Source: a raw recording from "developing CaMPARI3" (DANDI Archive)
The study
CaMPARI is a fluorescent calcium sensor that violet light converts permanently from green to red while calcium is high. Its fluorescence also dims reversibly on binding calcium, opposite in sign to GCaMP. The authors expressed CaMPARI1 and candidate variants in mice with viral vectors and compared them by two-photon imaging of living visual cortex.

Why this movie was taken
It samples variant 11 in living mouse phpV11-5 (P60), delivered by retro-orbital injection of a PHP.N-capsid virus, during visual stimulation whose type and timing are not stored. Excitation 950 nm; depth 160 µm by the recording's name. Left: fluorescence, fixed contrast. Right: same area, fall below each pixel's 85th percentile in noise units, white = dimming. Clip 0 to 59.6 s, 150 frames, 0.4 s each (12 raw frames averaged, 30 Hz), from raw frames 7507-9306 of 9640. It is a 172x172 px crop of 512x512, enlarged 2-fold and smoothed in time and space; place and time were chosen using the authors' traces, so not a random sample. Scale unknown; orientation may be rotated or mirrored. Motion and bleaching are uncorrected; noise, tissue movement, bleaching, stray light or vessel shadows can also appear on the right.

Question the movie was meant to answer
Does the fluorescence of this variant change during visual stimulation, and if so where, when and is it reversible?

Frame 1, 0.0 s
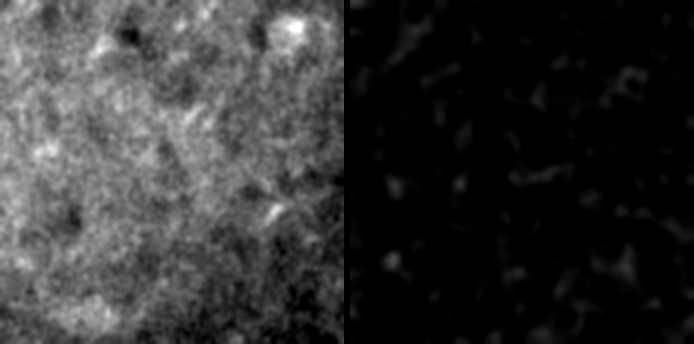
The tissue is visual cortex of a living mouse, probably upper layer 2/3 at this depth, where neuron cell bodies sit in a dense felt of axons, dendrites and synapses (neuropil). The virus has delivered CaMPARI variant 11, in which calmodulin and its target peptide are coupled to a green fluorescent protein. When a neuron fires, calcium enters through voltage-gated channels and synaptic receptors, binds calmodulin and dims the fluorescence; as pumps and exchangers clear it, the sensor should brighten again. Without violet light no permanent conversion is expected, so the test is whether visual drive produces this reversible dimming, and whether in single cells or the shared neuropil.

At the start the sensor fills the neuropil with a diffuse, mottled glow. A bright rounded body near one corner and a broader, fainter one near the opposite edge are probably labelled somata, while short bright streaks may be dendrites. Dark gaps could be unlabelled cells or vessels. The dimming map holds only faint scattered patches, none filling the likely somata, so most of the tissue is near its bright, low-calcium level. One small ring of weak dimming could outline a cell's cytoplasm around its nucleus, but at this strength noise explains it equally well.

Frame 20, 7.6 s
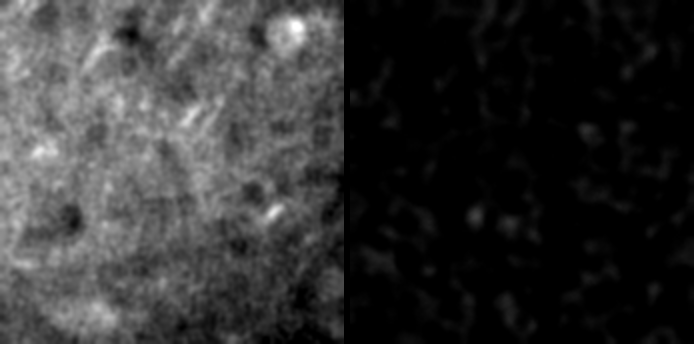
The cortex stays near its low-calcium level for these 7.6 s: no cell body or process dims and holds that dimming. Around 1.2 s the neuropil loses about 1% of its fluorescence across nearly the whole field, seen as a faint lacy dimming. It has mostly recovered by 2.4 s and is almost absent at 4.0 s. A brief shared synaptic volley could do this, since visual cortex neuropil is known to vary coherently over at least 200 µm (PMC5519560). Changing blood absorption is an equal candidate, because calcium-blind GFP in the same layer also shows changes of about 1% (PMC12119086). It is too small to call a response.

The two likely somata keep their brightness, apart from that shared dip. The small ring seen at the start does not persist, which favours noise over a cell's cytoplasm. The gaps and fibres keep their places, so tissue movement is a poor explanation.

Layer 2/3 neurons are known to fire sparsely, so quiet cells are plausible, but the stimulus may be off, or this variant's response to a few spikes may be too small to see.

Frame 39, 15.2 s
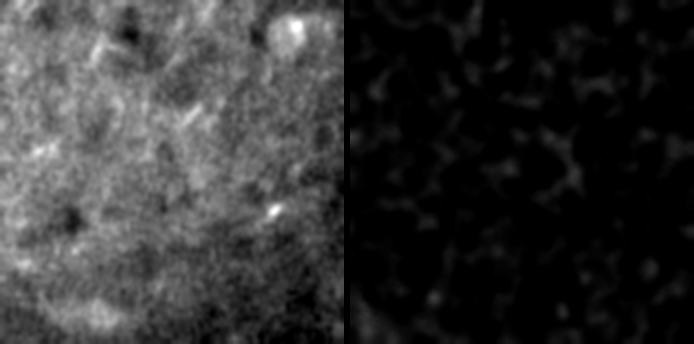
The cortex stays mostly at its low-calcium level until about 12.8 s, apart from a brief field-wide dip near 11.6 s; then the neuropil shows a weak dimming at 14.0 s that is stronger by 15.2 s. It follows no single cell. Both likely somata and the short bright process near the unlabelled gaps stay bright, so there is no sign of spiking strong enough to load a cell body with calcium.

If the dimming is calcium, it probably reflects entry into many axon terminals and dendrites at once, as incoming synaptic activity can raise neuropil calcium while nearby somata stay silent. However, the loss is only about 1%, as small as the reversible dip near 1.2 s, and photon noise breaks so shallow a loss into lacy patches. Changing blood absorption could lower the signal equally. Movement is less likely, because the fibres and gaps keep their positions and contrast.

A curved strand in mid-field resembles part of a cell's rim, but it appears only at 15.2 s.

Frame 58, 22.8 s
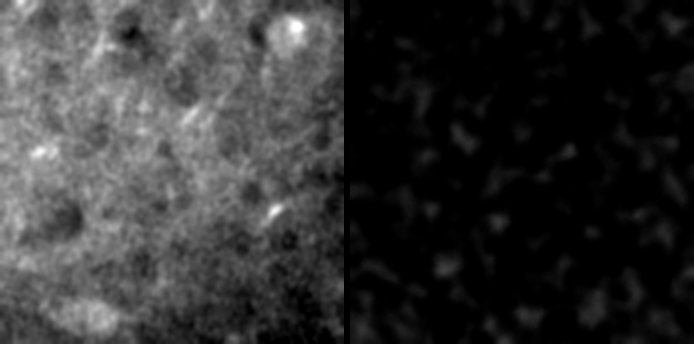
The neuropil does not hold the weak dimming of 15.2 s: it peaks near 15.6 s, thins out and is almost gone by 19.2 s, so the sensor is back near its bright, low-calcium level. Weak dimming returns from 21.6 s, is deepest at about 22.0 s and is easing by 22.8 s. The curved strand in mid-field does not persist, so it was probably not a cell's rim.

The bright patches on the map change places, but the loss beneath them is shared by almost the whole field and is only about 1%. The patchwork is therefore probably photon noise on a shallow common dip, and its changing shape says nothing against a shared synaptic source. Nor does it prove one: blood absorption or slight changes in illumination could also dim the whole field together. The fibres and gaps hold still, which argues against movement.

Both likely somata and the bright process near the gaps show no sustained dimming. The corner soma drops by 2 to 3% near 21.6 s, which is no larger than noise in neuropil areas of its size. Sparse firing too weak for this variant to report remains possible.

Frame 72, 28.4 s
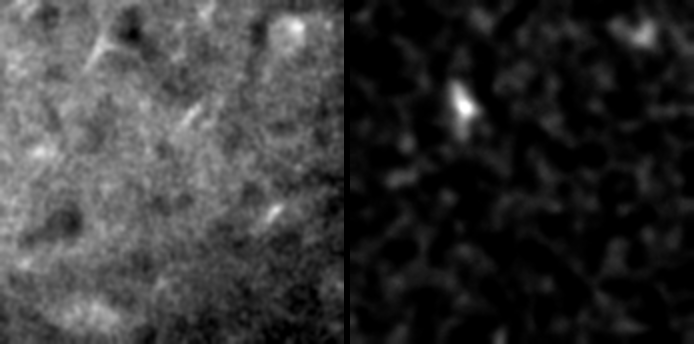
The cortex now shows its first dimming clearly above the flicker. Between 27.6 and 28.4 s a compact, elongated patch, about as long as the corner soma but narrower, loses about a tenth of its fluorescence after staying bright since 22.8 s. Averaging the preceding seconds shows that the patch lies on one side of an arch of sensor around a darker centre. This is probably cytoplasm curving around a nucleus in a small or poorly outlined cell body, though curved processes are possible. If so, one neuron has probably fired, and channel-driven calcium entry could load the sensor this fast.

The corner soma dims too, by about 6% over its whole body including the bright cap, while the field as a whole loses about 2%. The soma's outline stays put. Shared excitation could link these sites, and the field-wide part could be neuropil calcium or a change in blood absorption. The other likely soma falls no more than the field.

Movement is a weak explanation: bright spots about a cell-width from the patch keep their brightness while the rim loses about 14% at its brightest point. A very small depth shift at one place cannot be ruled out. Smooth recovery of the same rim would favour calcium.

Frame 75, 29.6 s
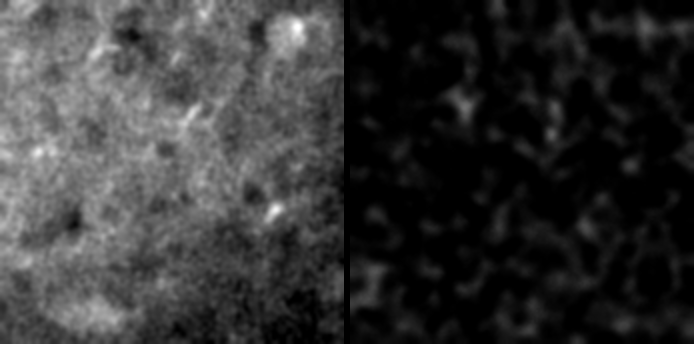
The dimmed rim is recovering, but has not finished. It stays at its lowest through 28.8 s, begins to brighten at 29.2 s and has regained about half its loss by 29.6 s, when it is still the strongest dimming in the field. The loss is therefore reversing, unlike bleaching or permanent conversion. If calcium caused this, the cell or process has probably stopped firing, and pumps and exchangers are clearing the calcium, letting calmodulin release it and the sensor brighten.

The corner soma also brightens only partly, from about 6% below its bright level to about 4%, again over its whole body and with an unchanged outline.

The bright rim is returning in the same place, while the spots beside it have hardly changed. A fibre sliding out of focus and back should disturb its neighbours or come back displaced, so local calcium is now the likelier reading, though a tiny depth shift is still possible. A repeat at the same rim would strengthen it.

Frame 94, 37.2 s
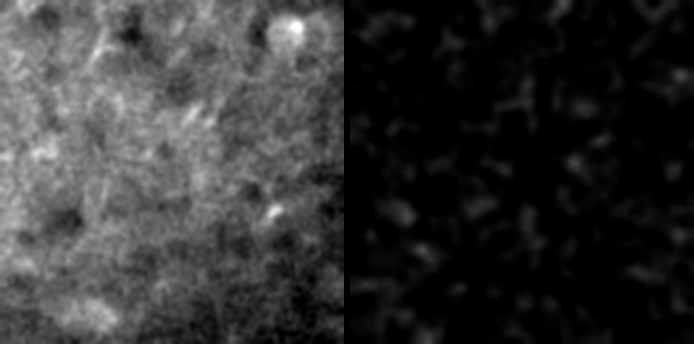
The corner soma dims a second time before the cortex quietens. It falls again from 29.6 s to about 7% below its bright level at 30.4 s, over its whole body and bright cap, while the field loses about 2%, and recovers most of this by 31.6 s. Its outline does not move, so a shifting cell edge does not explain it. A second calcium rise, perhaps from another few spikes, could; local changes in blood absorption beside it are possible, since its bordering gap may be a vessel. A shallower loss, near 4%, follows at 32.4 to 33.6 s and fades by 37.2 s.

The dimmed rim has regained most of its brightness by about 30.0 s, a little over a second after its lowest point, and does not dim strongly again here. The two sites thus part ways: they fell together at 28.4 s, but only the soma falls again at 30.4 s. One common focal shift would not readily do that.

The neuropil's field-wide loss eases by 34.8 s and returns weakly by 37.2 s as faint scattered spots. The other likely soma dips slightly near 33.6 s, no more than noise allows.

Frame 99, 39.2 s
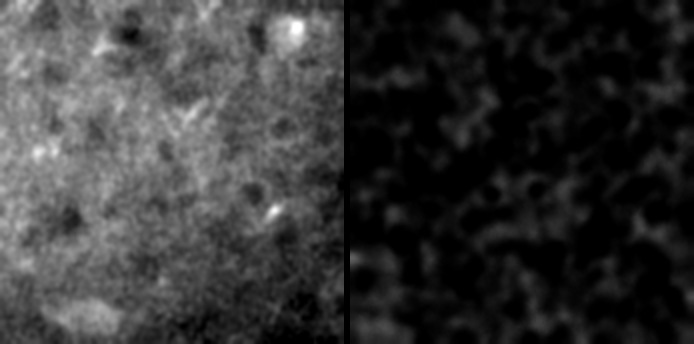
The neuropil loses a little fluorescence over the whole field, about 1% between 37.2 and 39.2 s, but no cell responds clearly. The faint, lacy dimming never approaches the strength of the 28.4 s event. A small elongated spot brightens on the map at 37.6 to 38.0 s, then fades; it is no stronger than the flicker.

Weak calcium entry into many axons and dendrites could produce such a shared loss. So could more blood in the vessels above, which absorbs light, or a slight change in illumination. Movement is not favoured, because the processes and gaps keep their positions and their contrast within noise.

The corner soma does not join in: it stays within about 1% of its bright level while the surrounding neuropil falls. Its calcium is therefore probably low. The second soma dips by about 2% at 39.2 s, like the field. A loss confined to neuropil would suit synaptic calcium somewhat better than a shadow over everything, but the difference is small and should not be leaned on.

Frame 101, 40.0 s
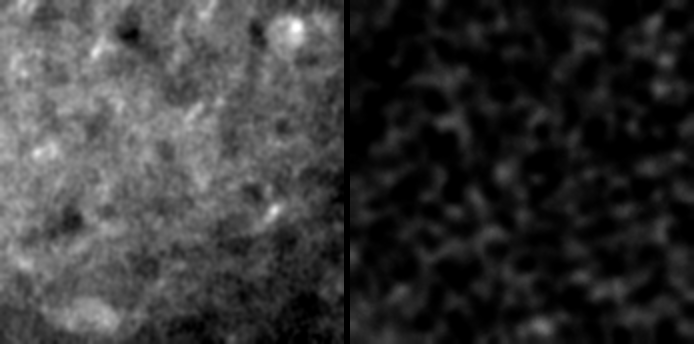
The neuropil's shared dimming deepens to about 2.4% below its bright level at 40.0 s, the lowest so far. Still it shows no organised calcium response: every part of the field has lost some signal, while the bright spots on the map are small and shift from moment to moment. That is what photon noise makes of a shallow, common loss.

The corner soma now drops as well, from near its bright level at 39.2 s to about 4% below it. This brings it close to the field's own loss, so it is not evidence of spikes in that cell. The second soma also falls with the field. The slightly stronger spot beyond the second soma is no larger than other flicker once the common loss is allowed for.

Dispersed synaptic calcium too small for this variant to resolve cell by cell is one explanation; blood absorption or illumination is another. The fibres and gaps show no change in place or contrast beyond noise, so a focal shift is not needed.

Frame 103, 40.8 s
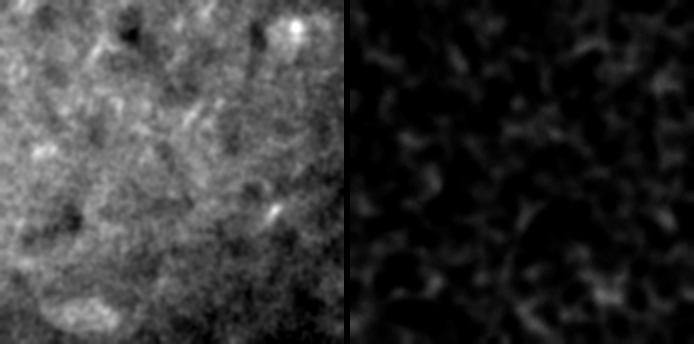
The neuropil drifts back toward its bright, low-calcium level: the field regains a small part of its loss by 40.4 s and about a quarter by 40.8 s, leaving scattered faint spots. A small curved spot and another in the dim neuropil beyond the second soma hold briefly. Both stay far weaker than the 28.4 s event, and smoothing could carry noise that long, so neither shows that a dendrite has taken up calcium.

The corner soma remains about 3% below its bright level, hardly more than the field, while the second soma is back at its bright level. No cell stands out from its surroundings strongly enough to suggest spiking.

The signal's slow, field-wide return could mean that weak synaptic calcium is being cleared, or that blood absorption is easing. It rules out bleaching as the whole cause of the dip. The processes and gaps hold their positions and contrast, so tissue movement is not supported.

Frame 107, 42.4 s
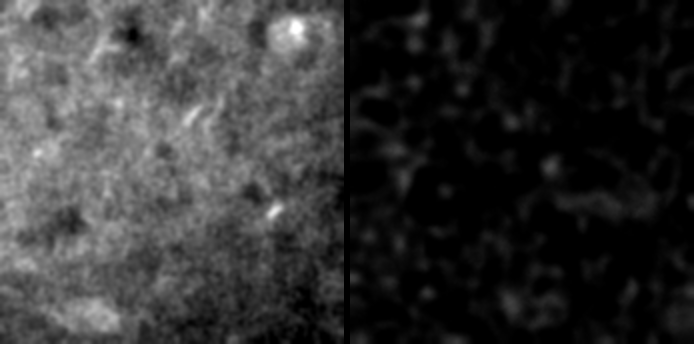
The cortex continues back toward its low-calcium level: the shared dimming left at 40.8 s eases until 42.0 s, and the spot in dim neuropil beyond the second soma fades. The corner soma has returned to its bright level by 41.6 s and the second soma stays close to its own, so nothing suggests strong spiking in a cell body.

One small patch of neuropil dims from 41.2 s, is clearest at 41.2 to 41.6 s and has gone by 42.0 to 42.4 s. A brief calcium rise in a dendrite could do this, but the loss is only 3 to 4% beyond the field's, a size that chance brightening also reaches. Noise is the simplest reading.

A faint elongated band forms across the short bright process and its neighbouring gap by 42.4 s. It is too weak and too new to call synaptic calcium. Fibres nearby seem to sharpen or shrink, but by no more than photon noise would make them, so they do not show that the focus has moved.

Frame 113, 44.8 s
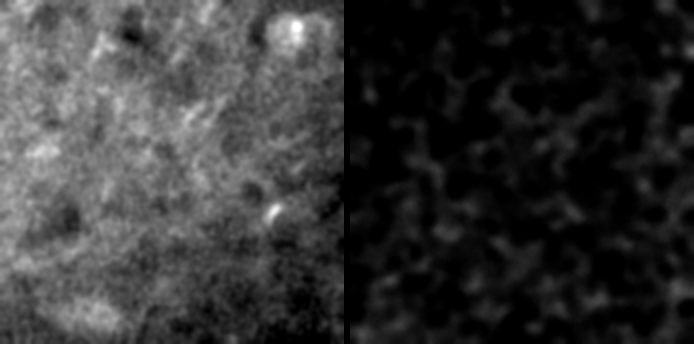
The neuropil still shows no organised calcium response: a shallow field-wide loss of about half a percent to one percent comes by 43.2 s, eases by 44.0 s and returns at 44.8 s. The lacy pattern differs each time, as noise on a common dip would. The band across the short bright process breaks up by 43.2 s, so it was probably not synaptic calcium.

One small spot beside the mid-field streak strengthens until about 42.8 to 43.2 s and is almost gone by 44.4 s. Its smooth, reversible course would suit calcium entering and leaving a short piece of dendrite. But its loss, about 5% beyond the field's, is at the edge of what noise produces somewhere in most stretches of the recording, and smoothing gives noise the same rounded course. The streak beside it flickers in brightness without moving, so a focal shift is not shown either.

The corner soma dips by about 2% with the field and recovers, and the second soma does not stand out. Strong spiking there remains unsupported.

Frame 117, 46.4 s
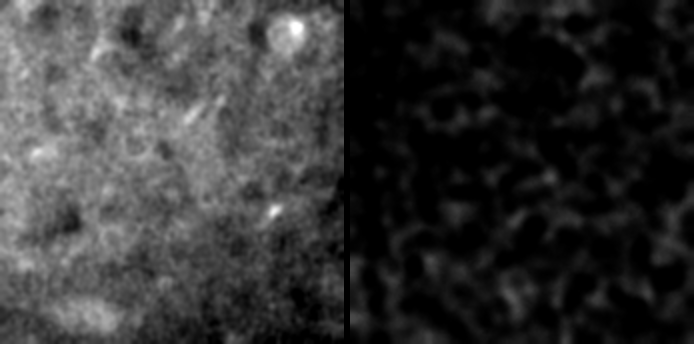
The neuropil stays slightly below its bright level, by a little under 2% throughout, and no cell answers. A spot beside the gap next to the short bright process dims weakly from 44.8 s, is most compact at 45.6 to 46.0 s and melts into the background by 46.4 s. A dendrite segment taking up calcium and clearing it within a second could do this, but the spot is far weaker than the 28.4 s event and no stronger than flicker elsewhere, so noise is the likelier cause.

The corner soma keeps a round outline with a brighter cap on one side. The cap probably marks thicker cytoplasm or concentrated sensor. The soma stays within about 1% of its bright level even though the field is lower, so its calcium is probably near rest and strong spiking is unsupported. The second soma is 2 to 3% down, hardly more than the field.

The remaining faint patches change places, as noise would. The cells and fibres show no displacement, so movement need not be invoked.

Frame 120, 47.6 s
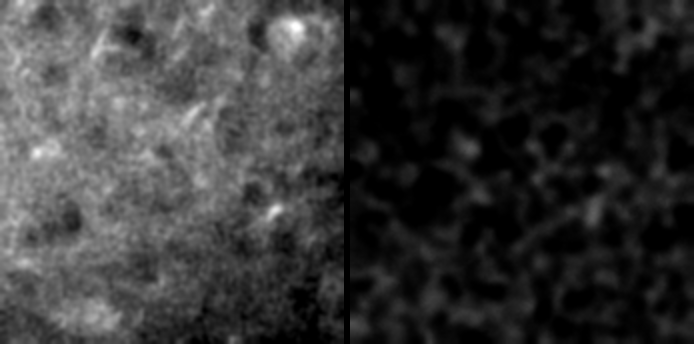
The neuropil's shared loss deepens again, to about 2.4% below its bright level at 47.2 s, as low as at 40.0 s, and starts to ease by 47.6 s. Nearly the whole field takes part, so either weak synaptic calcium shared by many processes or a passing change in blood absorption could cause it. It still does not single out a cell.

An arch of weak dimming in mid-field at 46.8 s breaks up within 0.4 s. A narrow spot beside the gap next to the short bright process appears at 47.2 s and is more compact at 47.6 s; another grows beside a small mid-field ring. Calcium entering short dendrites could do this, but both are as faint as spots that noise makes elsewhere.

Both likely somata fall by about 2% together with the field and dim faintly over most of their area. Because their surroundings fall almost as much, this is not evidence of spikes in those cells. Their outlines stay in place, so a change of focus is not supported.

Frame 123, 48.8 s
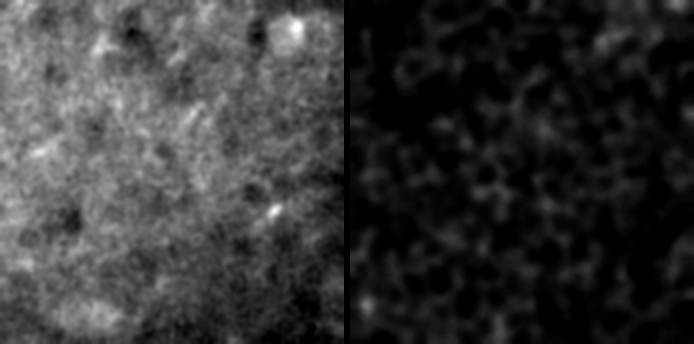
The neuropil eases slightly and then dims again, from about 1.8% below its bright level at 48.0 s to 2.1% at 48.8 s, without an organised calcium response. The spots beside the small mid-field ring and beside the gap next to the short bright process are largely gone by 48.0 s. Both were as faint as the flicker, so their recovery does not show a dendrite clearing calcium.

The corner soma dims weakly over its whole body, reaching about 4% below its bright level at 48.8 s. This is only 1 to 2% more than the field, within what noise gives areas of that size, so a few spikes are possible but not shown. A patch of weak dimming also covers the neighbourhood of the gap bordering it. The soma's outline and that gap keep their place and contrast, so sharper focus does not explain the patch.

A compact spot in neuropil beside the second soma holds from 48.4 to 48.8 s. Its loss is about 6% beyond the field's, slightly above ordinary flicker, but it is tiny and brief, and smoothed noise could make it. The second soma falls no more than its surroundings allow.

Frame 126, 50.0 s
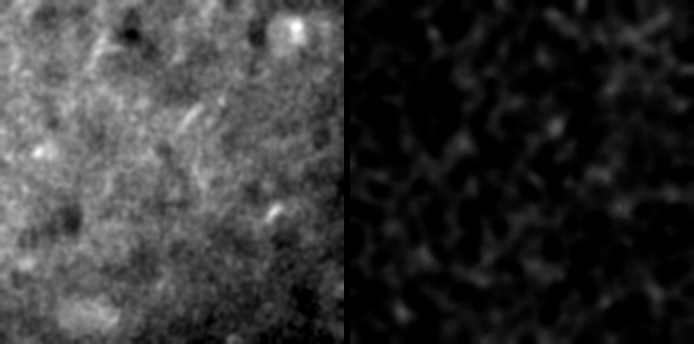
The corner soma is now slightly dimmer over its whole body, 4 to 5% below its bright level from 49.6 to 50.0 s, while the field is about 2% down. A few spikes could raise its calcium this much, but the excess over the field is only about 2%, and noise gives neuropil areas of the same size such dips too. It is clearly smaller than the soma's two dips near 28.4 and 30.4 s. Its outline does not change.

The neuropil otherwise shows no organised response. The spot beside the second soma is gone by 49.2 s, so it did not last. A faint neuropil patch is clearest at 49.2 s and gone by 50.0 s, no stronger than the flicker.

One weak spot beside the mid-field streak grows from 49.2 to 50.0 s and tightens as it does so. A short dendrite gaining calcium could do this, but the loss is only 3 to 4% beyond the field's. The streak itself keeps its place, so fibres sliding through the focal plane are not a better explanation than photon noise.

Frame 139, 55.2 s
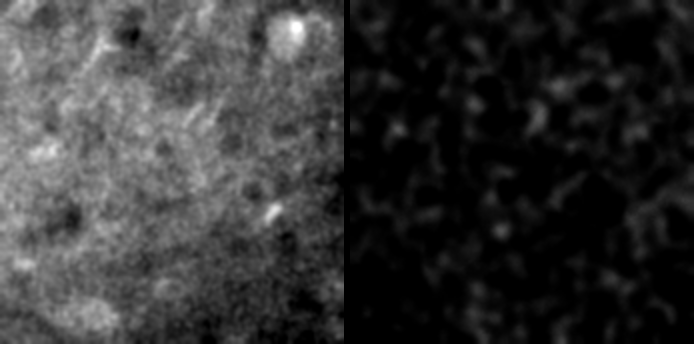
The whole field climbs back toward its bright, low-calcium level and then slips again. The shared loss is about 2% at 50.8 s, eases from 51.6 s and is below 1% from 52.8 to 54.4 s, so most of the dimming seen since about 38 s was reversible and cannot be bleaching. Weak calcium entry into many axons and dendrites, then clearance, could do this; so could a slow change in blood absorption.

The corner soma makes the larger return. It is about 5% below its bright level over its whole body at 51.2 s and is at least as bright as ever by 54.4 s. That swing exceeds the field's, so slow calcium clearance in this cell is possible. But it is gradual and takes over three seconds, unlike the sharp dips near 28.4 and 30.4 s, and a dark gap that may be a vessel lies beside it.

Weak patches return at 55.2 s as the field dims again. The clearest, curved one lies over the mid-field streak, but at about 4% beyond the field's loss it is no stronger than noise. The second soma follows the field. No fibre or cell outline moves, so a focal shift is not supported.

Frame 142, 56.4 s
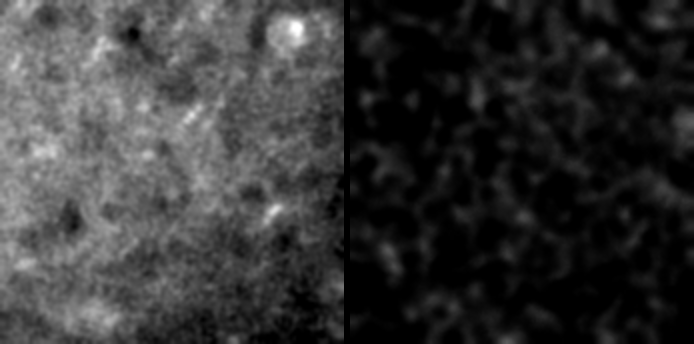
The neuropil still shows no organised calcium response: the shared loss reaches about 2% again by 56.0 s and eases slightly by 56.4 s, while its clearest patches weaken or change place. The curved patch over the mid-field streak fades from 55.6 s and is gone by 56.4 s. A fibre clearing calcium would recover this way, but the patch never rose above the flicker, so its course carries little weight.

A broader weak patch grows from 56.0 to 56.4 s in dim neuropil at the edge of the field, below the corner soma. It is too faint and too new to call synaptic calcium.

The corner soma dips by about 3% with the field at 56.0 s and starts to recover. The second soma dims faintly over most of its area at 56.0 to 56.4 s, by about 3%. Because the neuropil around it has lost about 2%, only some 1 to 2% is its own, which is within noise. Both somata keep their place, so neither spikes nor movement need be invoked.

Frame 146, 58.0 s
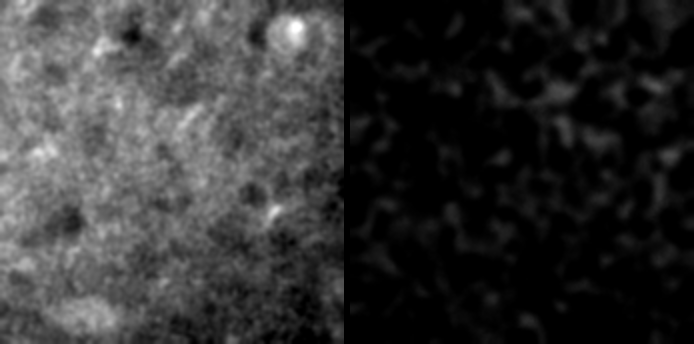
The neuropil regains nearly half of the faint, field-wide loss seen at 56.4 s, but still shows no organised calcium response. The broad patch at the field edge below the corner soma weakens at 56.8 s and has gone by 57.2 s, so it was not the start of sustained synaptic calcium.

A small patch between the mid-field streak and the corner soma appears by 57.2 s, is most compact at 57.6 s and spreads, slightly weaker, by 58.0 s as other patches appear nearby. Calcium entering short dendrites could do this, but its loss is about 5% beyond the field's at one spot, a level noise reaches elsewhere, and it stays far fainter than the 28.4 s event.

Both likely somata have returned to within 1 to 2% of their bright level, so strong spiking remains unsupported. The cells, fibres and gaps hold their positions and contrast within noise, so shifting focus is not supported either.

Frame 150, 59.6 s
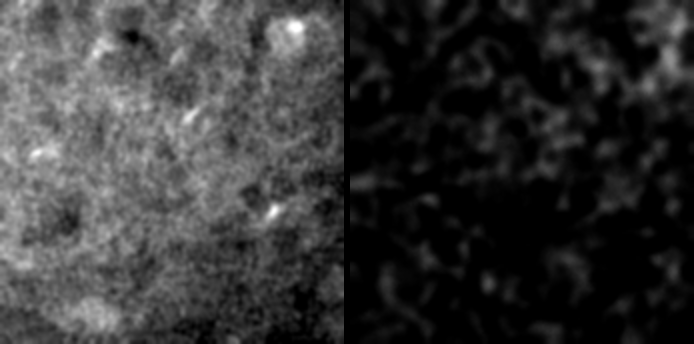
The neuropil between the corner soma and the field edge begins to lose fluorescence: a curved band forms by 59.2 s and strengthens at 59.6 s into a broad area about 6% below its earlier level after allowing for the field. It is weaker and much wider than the compact 28.4 s event. A paler ring-shaped profile beside the corner soma, possibly another labelled cell, lies within it. Synaptic calcium entry into local dendrites and axons could start this way, but a shadow from a vessel could as well, and the recording ends before recovery can be tested.

The corner soma falls by about 4%, roughly 2% more than the field, while the second soma stays close to the field. The picture is grainier at the very end because fewer moments contribute to the smoothing, so softened outlines there do not show movement.

Over the minute, variant 11 shows one compact, reversible dimming clearly above the flicker, on a probable cell rim at 28.4 s, with smaller whole-body dips of the corner soma at 28.4 and 30.4 s. The rim did not dim again. Without stimulus times none of this can be tied to visual drive.

